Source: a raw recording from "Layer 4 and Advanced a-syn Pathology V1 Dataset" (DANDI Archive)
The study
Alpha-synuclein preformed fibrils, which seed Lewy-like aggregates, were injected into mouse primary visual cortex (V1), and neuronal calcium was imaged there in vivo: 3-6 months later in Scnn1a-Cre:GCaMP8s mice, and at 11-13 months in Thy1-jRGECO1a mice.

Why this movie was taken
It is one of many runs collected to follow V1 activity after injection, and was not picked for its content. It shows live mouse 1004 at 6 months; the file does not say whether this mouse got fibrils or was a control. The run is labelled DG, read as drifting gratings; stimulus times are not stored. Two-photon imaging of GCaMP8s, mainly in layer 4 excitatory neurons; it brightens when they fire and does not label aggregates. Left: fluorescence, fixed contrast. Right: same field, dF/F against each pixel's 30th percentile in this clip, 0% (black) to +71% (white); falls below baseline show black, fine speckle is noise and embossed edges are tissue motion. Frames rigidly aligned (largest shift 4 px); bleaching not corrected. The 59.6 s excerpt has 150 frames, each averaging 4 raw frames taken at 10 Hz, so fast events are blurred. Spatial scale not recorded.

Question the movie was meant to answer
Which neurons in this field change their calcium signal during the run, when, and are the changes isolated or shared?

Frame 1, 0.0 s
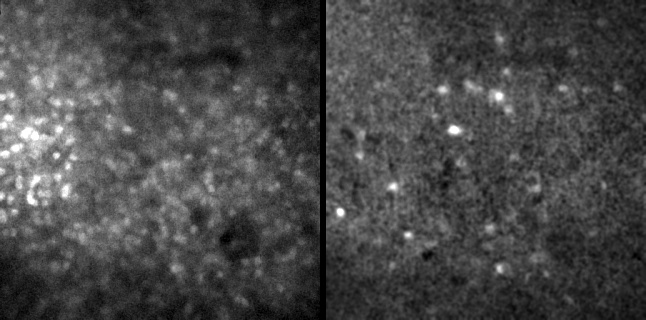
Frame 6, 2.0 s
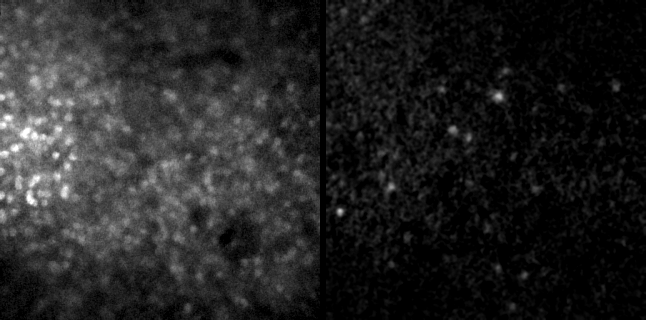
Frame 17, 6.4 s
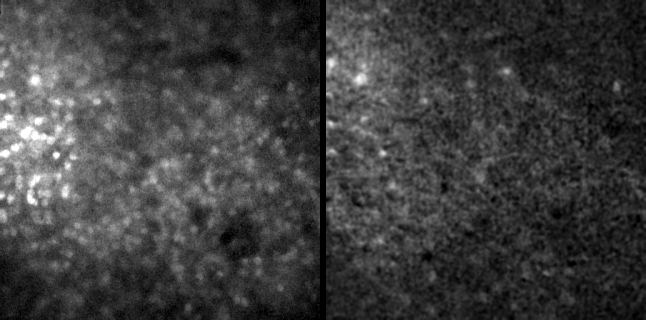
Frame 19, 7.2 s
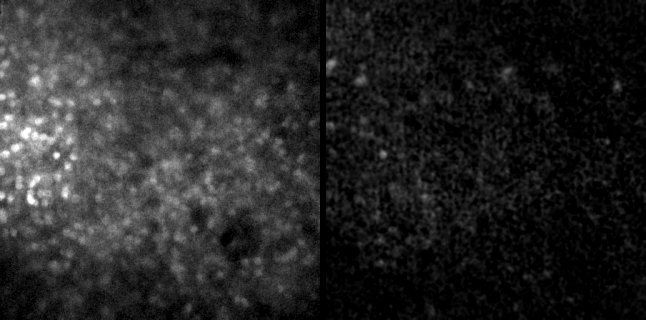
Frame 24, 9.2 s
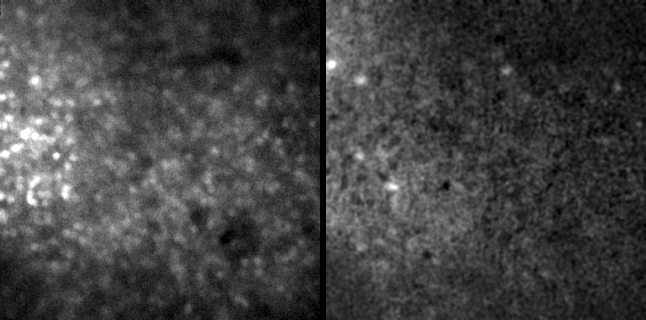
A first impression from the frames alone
The upper-gap pair is an earlier pair returning, and its soma is prominent when the main assemblies are absent. Frames: the notes date this soma from about 31 s, but a spot at the same position is visible at 0.0 s and again at 18.4-20.4 s. Its broader neighbour of 33-40 s lies where the bright, long-lasting upper-middle responder sat at 0.0-3.2 s, so the two positions are co-active at the start and again half a minute later. The soma is not evident in the sampled frames during the band (11.6-15.2 s) or the dispersed assembly (22.0-28.8 s), and appears in the gaps after each. Inference: it could prefer blank or offset periods, be suppressed when others are driven, or have different tuning. With few cycles this may be chance.

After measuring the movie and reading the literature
Two neurons light up again, no clear rule
One neuron in a mouse's visual cortex brightened four times in a minute, twice while other neurons were mostly quiet and twice while many were active, so its apparent avoidance of group activity is no more than chance would give among the 60 cells measured.

The test that matters most, alignment to grating times, cannot be run because they are not stored; the full recording was not available either. The test that could be added came out against the idea: when the soma's negative relation to the other cells is judged against the best of 60 measured cells, p=0.675, and 4 of 60 cells are negative at p<0.05 when about 3 are expected.

What is seen is the corrected chronology. The soma above the vessel-like gap returns at the same place, within about a pixel, at 0, 18-20 and 31-40 s. Its neighbour does so at 0 and 33-40 s, fainter and broader the second time. The soma's rises at 16-20 and 31-40 s exceed all 198 non-responding somata; at 0 s it only just does (0.139 against 0.138). The neighbour is clear at 0 and 31-40 s, not at 16-20 s.

Both are at baseline in the band and the dispersed assembly, as the reader said. But over the movie, 2 of the soma's 4 episodes occur when many cells are active, and it is raised in 2 of 5 population events. In 48-60 s it rises with the crowd (r above 0.8 at every threshold). The uncorrected r=-0.47 (p=0.004) weakens to -0.34 (p=0.06) with the lowest activity threshold, and to -0.11 against mean activity.

The two cells are correlated (r=0.60, p=0.021), but two other cells follow the soma more closely and 7.6% of 1,770 pairs are at least as correlated, so the pairing is not special.

Could processing produce this? Four-frame averaging blurs timing and can exaggerate slow co-activity, but cannot make a localised spot return. The dF/F panel's 30th-percentile baseline and flicker do alter apparent visibility, so I used the fluorescence panel relative to the surround. The 59.6-s excerpt leaves few episodes and cuts off the first and last, which can create an apparent opposition. Focus drift is not excluded: static texture accounts for 58% of the soma's variance, within the null for such slow traces, although its static neighbours stay flat.

Anticorrelated cells occur in four of five other movies; the pair cannot be retested. Neurons inactivated during V1 ensembles are already published (PMC11015011), as are neurons tuned to interstimulus periods (PMC8376248). Nothing is left as demonstrably new. The cause, blank preference, suppression, tuning or state, is untested, and nothing here bears on fibrils.

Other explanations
1. Different tuning or behavioural state (about 22%): plausible in V1 and compatible with sequential groups. Not testable without stimulus or behaviour times.
2. Blank/offset preference or active suppression (about 5%): off in both named assemblies, on after each. Against: raised in 2 of 5 population events, sign reversal in 48-60 s, family-wise p=0.675.
3. Focus, motion or vessel shadowing producing most of the signal (about 8%). For: six static-texture components explain 58% of S's variance and 32% of B's; removing them reduces S-activity r to -0.19 and S-B to 0.43; one of 198 static somata has r>0.6 with S. Against: that fit is within the null for slow traces (95th percentile 0.61) and at the ROI median of 0.58; 13 of 13 static somata near S change by at most 0.04 at 31-40 s; vessel-gap depth and width r=-0.04 and 0.13.
4. Different somata at the early times: not supported for S (centroids within about 1 px). For B, the later fainter and broader signal may include neuropil or an overlapping out-of-focus cell.
5. Fibril effect: untested; treatment unknown.

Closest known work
PMC11015011 (opened, passages), nearest: in layer 2/3 of awake mouse V1 under drifting gratings, ensembles have active neurons and an inactivated 'offsemble'; the two sets are about a fifth to a quarter of cells each (the text's percentages appear in a different order from its counts). Same: cells off while a group is on. Differs: layer 2/3, repeats, known stimulus times. Left as new here: nothing demonstrated; only a layer 4-targeted example over one minute.
PMC8376248 (opened, passages): recurring V1 ensembles; a supplement caption (Figure 1, supplement 5) describes neurons tuned to interstimulus periods and with negative locomotion correlation. Differs: stimulus and running were recorded.
PMC8643497 (opened, passages): striatal fibrils, somatosensory layer 2/3, hyperactivity and whisking-related synchrony; a different question.

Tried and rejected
Opposition to group activity as a rule: rejected by event counts and the family-wise test. Field-wide flicker: cancelled by core/annulus ratio. Vessel gap: no relation. Static and off-soma controls: do not reproduce the main events. Static-texture regression: weakens the result but is within its null. Same cells in other movies: different fields. A check failed on a library argument and gave no result. Could not be run: alignment to grating times, behaviour, treatment, and the 900 of 1,500 raw frames outside the excerpt.

